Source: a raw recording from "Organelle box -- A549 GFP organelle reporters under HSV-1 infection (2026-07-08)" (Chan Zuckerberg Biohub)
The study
Live A549 human lung adenocarcinoma cells, each well carrying one GFP-tagged organelle marker, were left uninfected or infected with mCherry-tagged herpes simplex virus 1 (HSV-1) at MOI 3 and imaged on a spinning-disk confocal every 3 h. The collection pairs organelle, label-free, nuclear and virus signals over time.

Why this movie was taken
It is one of 18 uninfected control fields (wells A4, D4) for the PEX3 marker, for comparison with 32 infected fields (wells B4, C4). It was not chosen for what it shows and may be uneventful. Four panels of one field: top left, GFP-PEX3 (peroxisomes), a maximum projection that may not span the cells' whole depth; top right, label-free phase, one plane; bottom left, the virus's mCherry channel, one plane; bottom right, Hoechst (DNA), one plane. No virus was added to this well. Seven frames, at 0, 3, 6, 9, 12, 15 and 18 h after virus was added to the infected wells; 0.351 µm per pixel. Contrast is fixed, gamma 0.7 for fluorescence; the brightest parts can saturate. Bleaching, drift and focus are uncorrected. Cells can move, divide or detach unseen between frames.

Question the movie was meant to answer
Without virus, what do the peroxisome signal, cell shape, nuclei and mCherry channel look like over 18 h, and does anything change?

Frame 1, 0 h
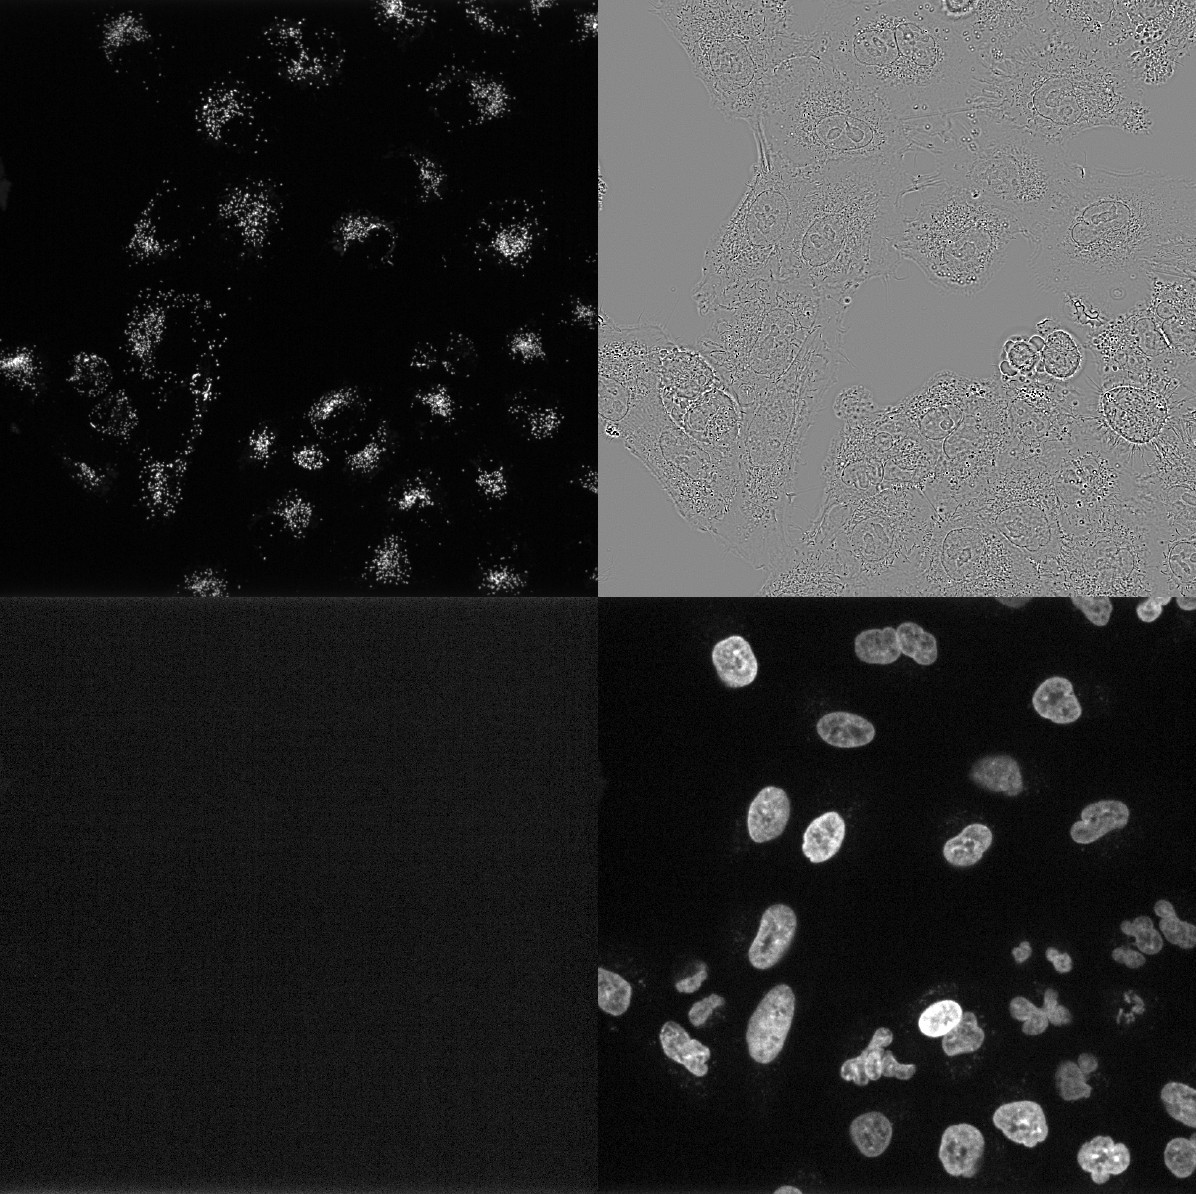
These are A549 lung adenocarcinoma cells whose peroxisomes carry GFP-PEX3, a membrane protein that docks PEX19 and helps insert other peroxisomal membrane proteins. Peroxisomes shorten very-long-chain fatty acids, start plasmalogen synthesis, handle hydrogen peroxide and host some antiviral MAVS signalling. They multiply by growth and fission and travel on microtubules. In other work, herpesviruses including HSV-1 increased peroxisome numbers, so this uninfected well shows what peroxisomes do without virus.

At the start the cells are well spread, in a subconfluent sheet with open spaces. Each holds many separate peroxisomes, usually densest beside the nucleus with a sparser scatter outward, probably reflecting the microtubule array. The population is cycling: one rounded cell, still anchored by fine retraction fibres, has condensed chromosomes in separate clumps, fitting prometaphase. Two rounded pairs with small, compact nuclei look like daughters of recent divisions, and both members of each pair contain peroxisomes.

Most nuclei are smooth ovals, but several in the crowded region are deeply lobed. Past faulty divisions could explain this, and since no virus was added, such shapes belong to the baseline. The mCherry channel shows only background, so no viral reporter expression is detectable.

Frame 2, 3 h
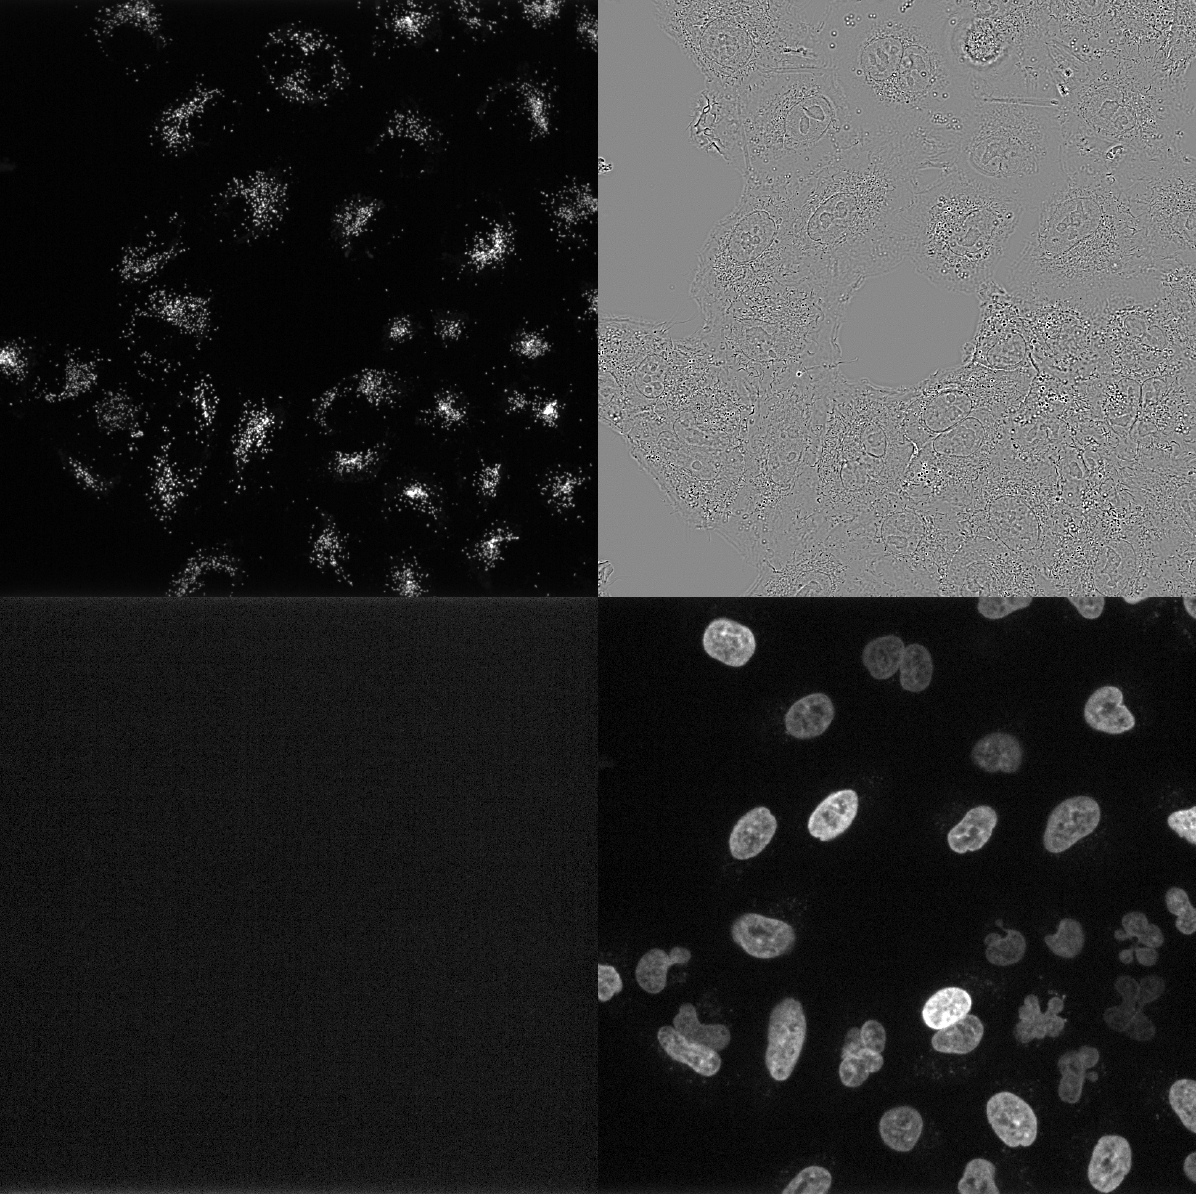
The cells that were in or just past mitosis have returned to interphase. The rounded daughter pair beside the open space has flattened and spread into the gap, and its small, compact nuclei have swollen and dimmed as chromatin decondensed. In each daughter, peroxisomes that were scattered through the rounded cell now form a tight cluster at a notch in the nucleus. The centrosome probably sits there, drawing peroxisomes along the rebuilt microtubule array. The other pair has also flattened.

The prometaphase cell is no longer rounded and seems to have started dividing in two. Four faint nuclear lobes lie in its place as two pairs, a thin boundary runs between the pairs in phase, and each side holds its own peroxisome cluster. A cleavage furrow has therefore probably formed, but the lobes still touch across it, so clean separation is unproven. Irregular nuclei in several post-mitotic cells support faulty mitotic exit as one source of the baseline lobing.

Peroxisomes elsewhere remain discrete and mostly perinuclear, although in one binucleate cell they have spread around both nuclei. A newly seen rounded cell near the upper edge lacks both in-plane DNA and the bright peroxisomes that fill mitotic cells here, so it is probably dying or already detached rather than dividing. mCherry stays at background.

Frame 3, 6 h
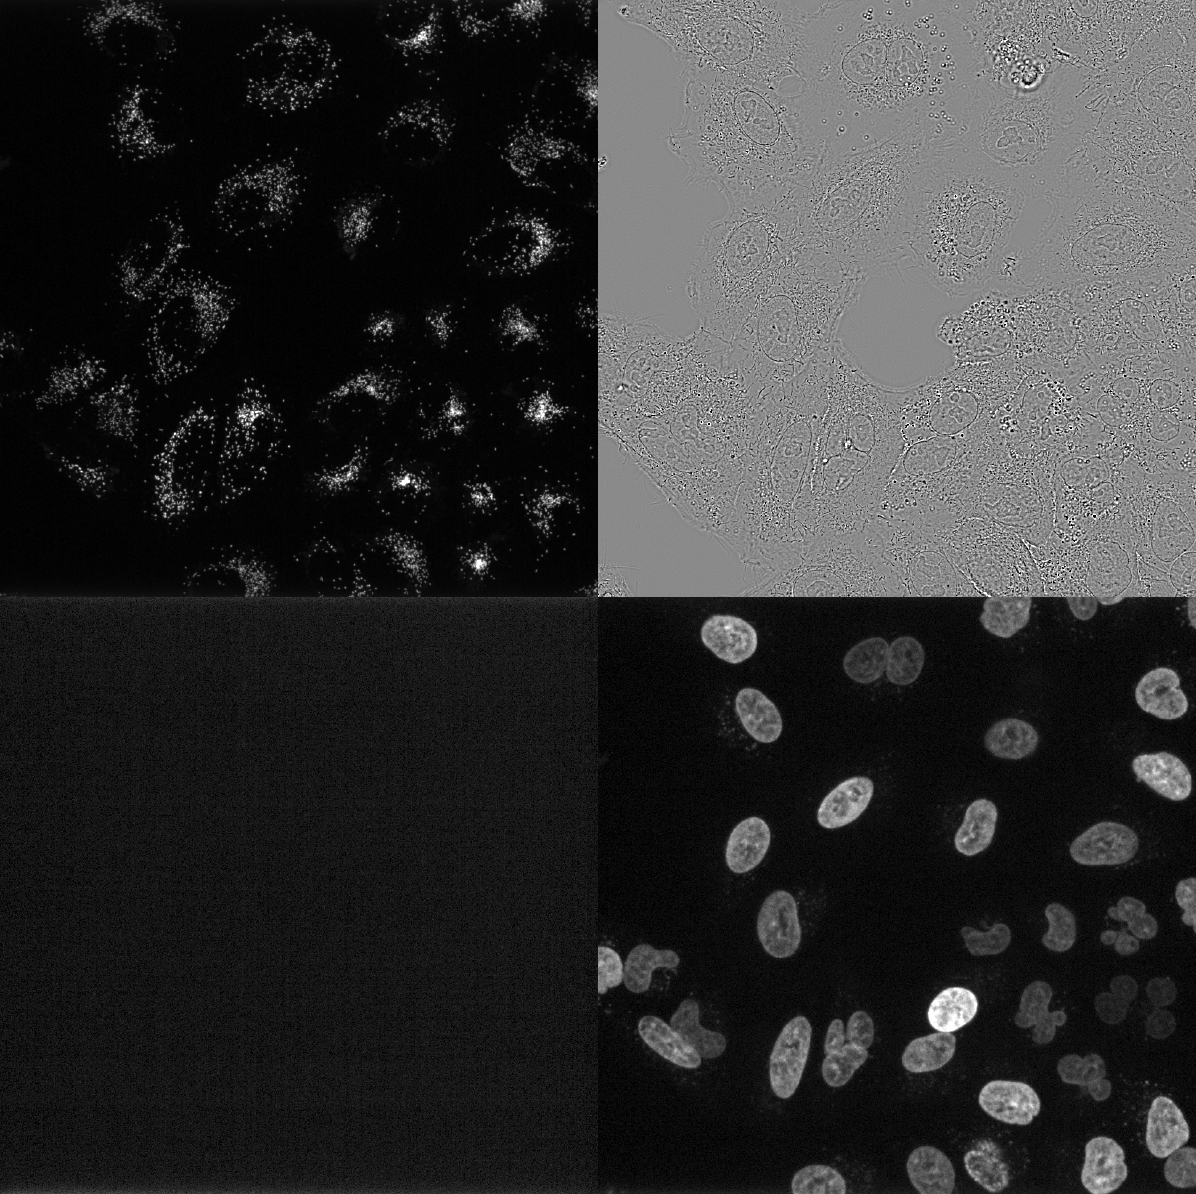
The cell that had been in prometaphase has probably failed cytokinesis. The boundary between its two pairs of nuclear lobes is no longer visible, and its two peroxisome clusters have become one tight cluster lying between the nuclear groups. That sequence fits a furrow that formed and then regressed, leaving one cell whose microtubules share a centre; two daughters pressed closely together remain possible. In the cells beside the gap, peroxisomes stay gathered in the nuclear notches, and one nucleus has become deeply crescent-shaped, which suggests a lasting centrosomal focus. The left-hand cell has pushed further into the shrinking gap.

Several larger, well-spread cells instead have peroxisomes loosened into arcs or rings around smooth oval nuclei. This looks like redistribution; a rise in number cannot be judged. The binucleate cell keeps its surrounding scatter.

The rounded cell without in-plane DNA is gone, and smaller refractile bodies lie close by, probably its remains. Near the lower edge, one nucleus has coarse, bright chromatin, possibly early mitotic condensation. mCherry remains at background.

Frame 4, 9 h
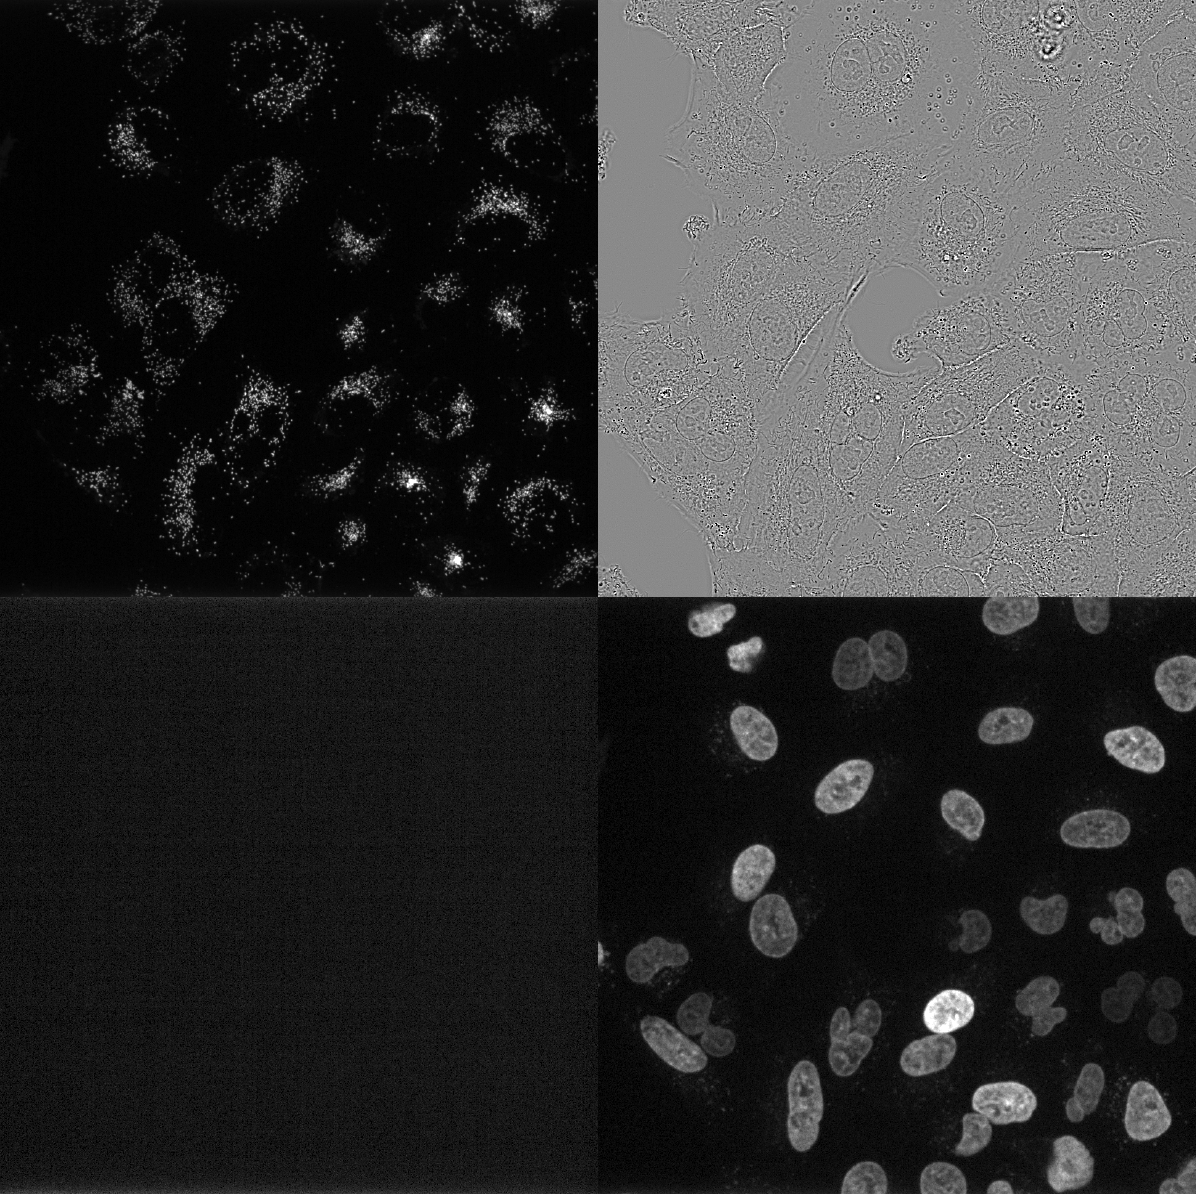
Another division took place unseen in this interval. The cell at the upper left, with one large oval nucleus at 6 h, has given way to two adjacent cells with small, bright, irregular nuclei, as expected just after mitosis while chromatin is still decondensing. Each has its own peroxisomes, so both daughters inherited some. The coarse-chromatin nucleus near the lower edge is gone; a small crescent nucleus and another cut off by the field edge may be its daughters, making mitosis likely but unproven.

In the two cells beside the gap, the nuclear notches have turned and the peroxisome clusters have shifted with them, strengthening the idea of a centrosomal focus that indents the nucleus. One cluster now faces the gap, perhaps reflecting cell polarity, and neighbouring cells continue to narrow that space. The failed-division candidate keeps one cluster between its two nuclear groups, favouring a single cell. In one large right-hand cell, peroxisomes have gathered into an arc on one side of the nucleus, so spreading is not one-way. mCherry stays at background.

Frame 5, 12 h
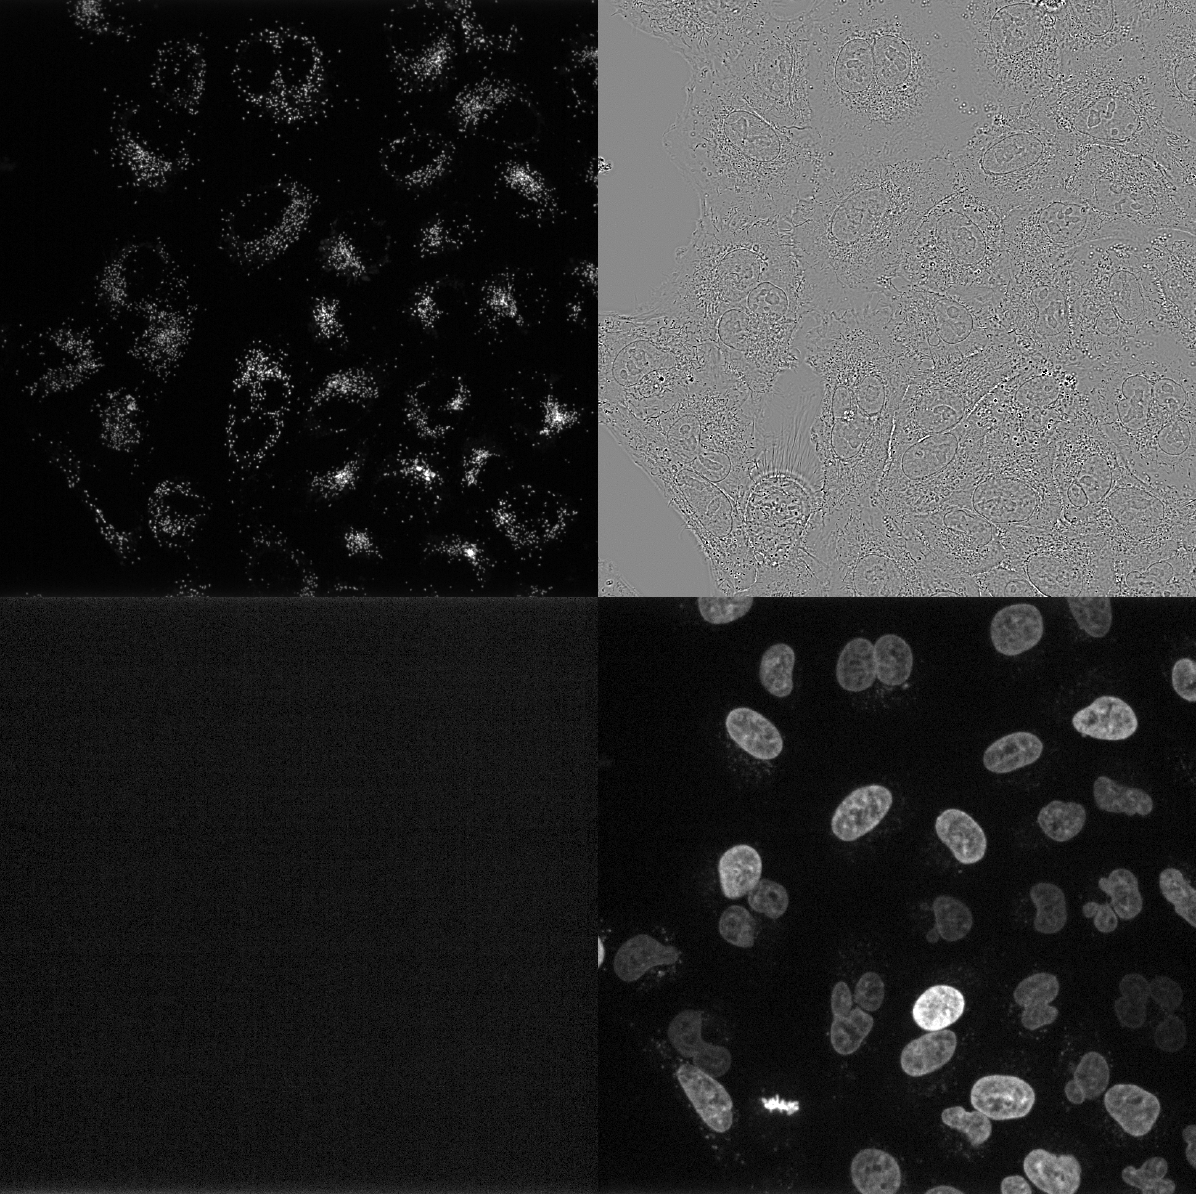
Cells have now closed the central open space completely, and division continues around it. Near the lower left, the cell with the long nucleus has rounded up into metaphase: its chromosomes lie in one bright, edge-on plate, and it pulled back to leave retraction fibres across newly exposed substrate. Its peroxisomes, banked along one side of the nucleus at 9 h, are now dispersed around a sparser centre, probably because the interphase microtubule array has been replaced by a spindle.

Two other cells probably divided unseen. The right-hand cell whose peroxisomes formed an arc has been replaced by two smaller, irregular nuclei, each with its own peroxisome cluster. At mid-left, one large oval nucleus has given way to two small, close nuclei sharing a peroxisome cloud, so cytokinesis is uncertain.

The upper-left daughters' nuclei have swollen and smoothed, and in the lower daughter peroxisomes ring the nucleus, so tight clustering does not always follow mitosis. The failed-division candidate keeps its single cluster. mCherry stays at background.

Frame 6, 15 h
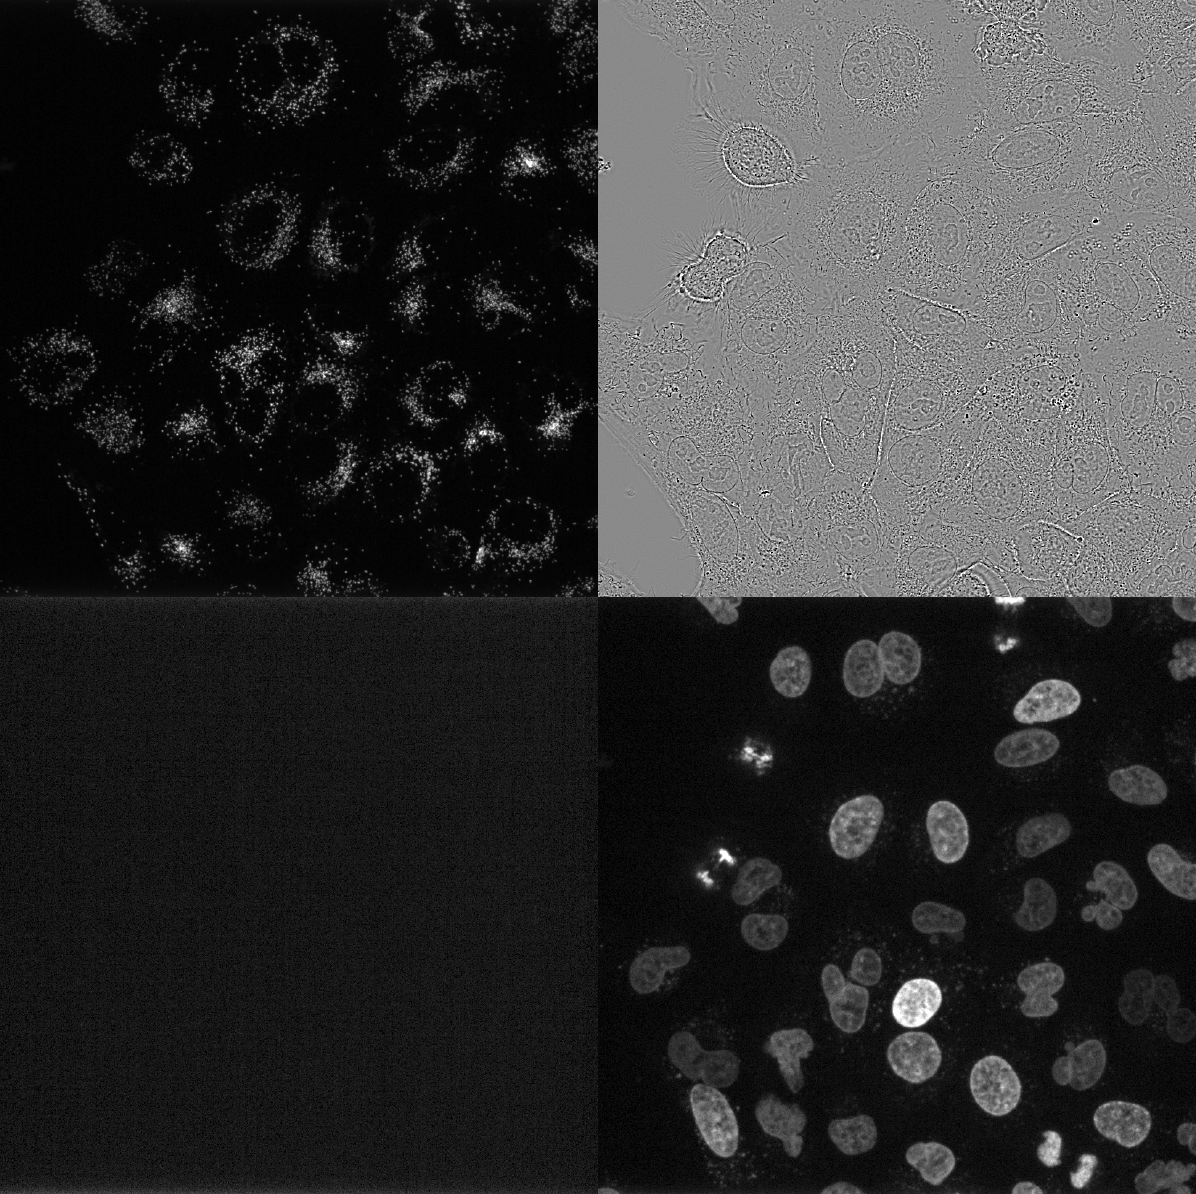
Several cells are caught dividing at once. The upper-left cell with the oval nucleus has rounded into prometaphase, its chromosomes in an irregular clump and its peroxisomes ringed around a sparse centre, as in the earlier metaphase cell. Just below, a pinched cell has two separated chromosome sets, fitting late anaphase with furrowing; its peroxisomes are dim, separate and scattered through both halves, so each future daughter is receiving some. A third rounded cell at the top edge has two condensed masses, probably anaphase. The two left-hand cells withdrew as they rounded, leaving retraction fibres.

The 12 h metaphase cell has apparently finished: two irregular nuclei lie there, and the spread cells have closed the gap it left. Each nucleus has a tight peroxisome cluster at its far end, probably marking rebuilt centrosomal arrays derived from opposite spindle poles. Near the lower right, two compact bright nuclei suggest another unseen division.

The mid-left paired nuclei have enlarged and separated but still flank one peroxisome cluster, leaving cytokinesis uncertain. mCherry remains at background, so this rounding belongs to the uninfected baseline.

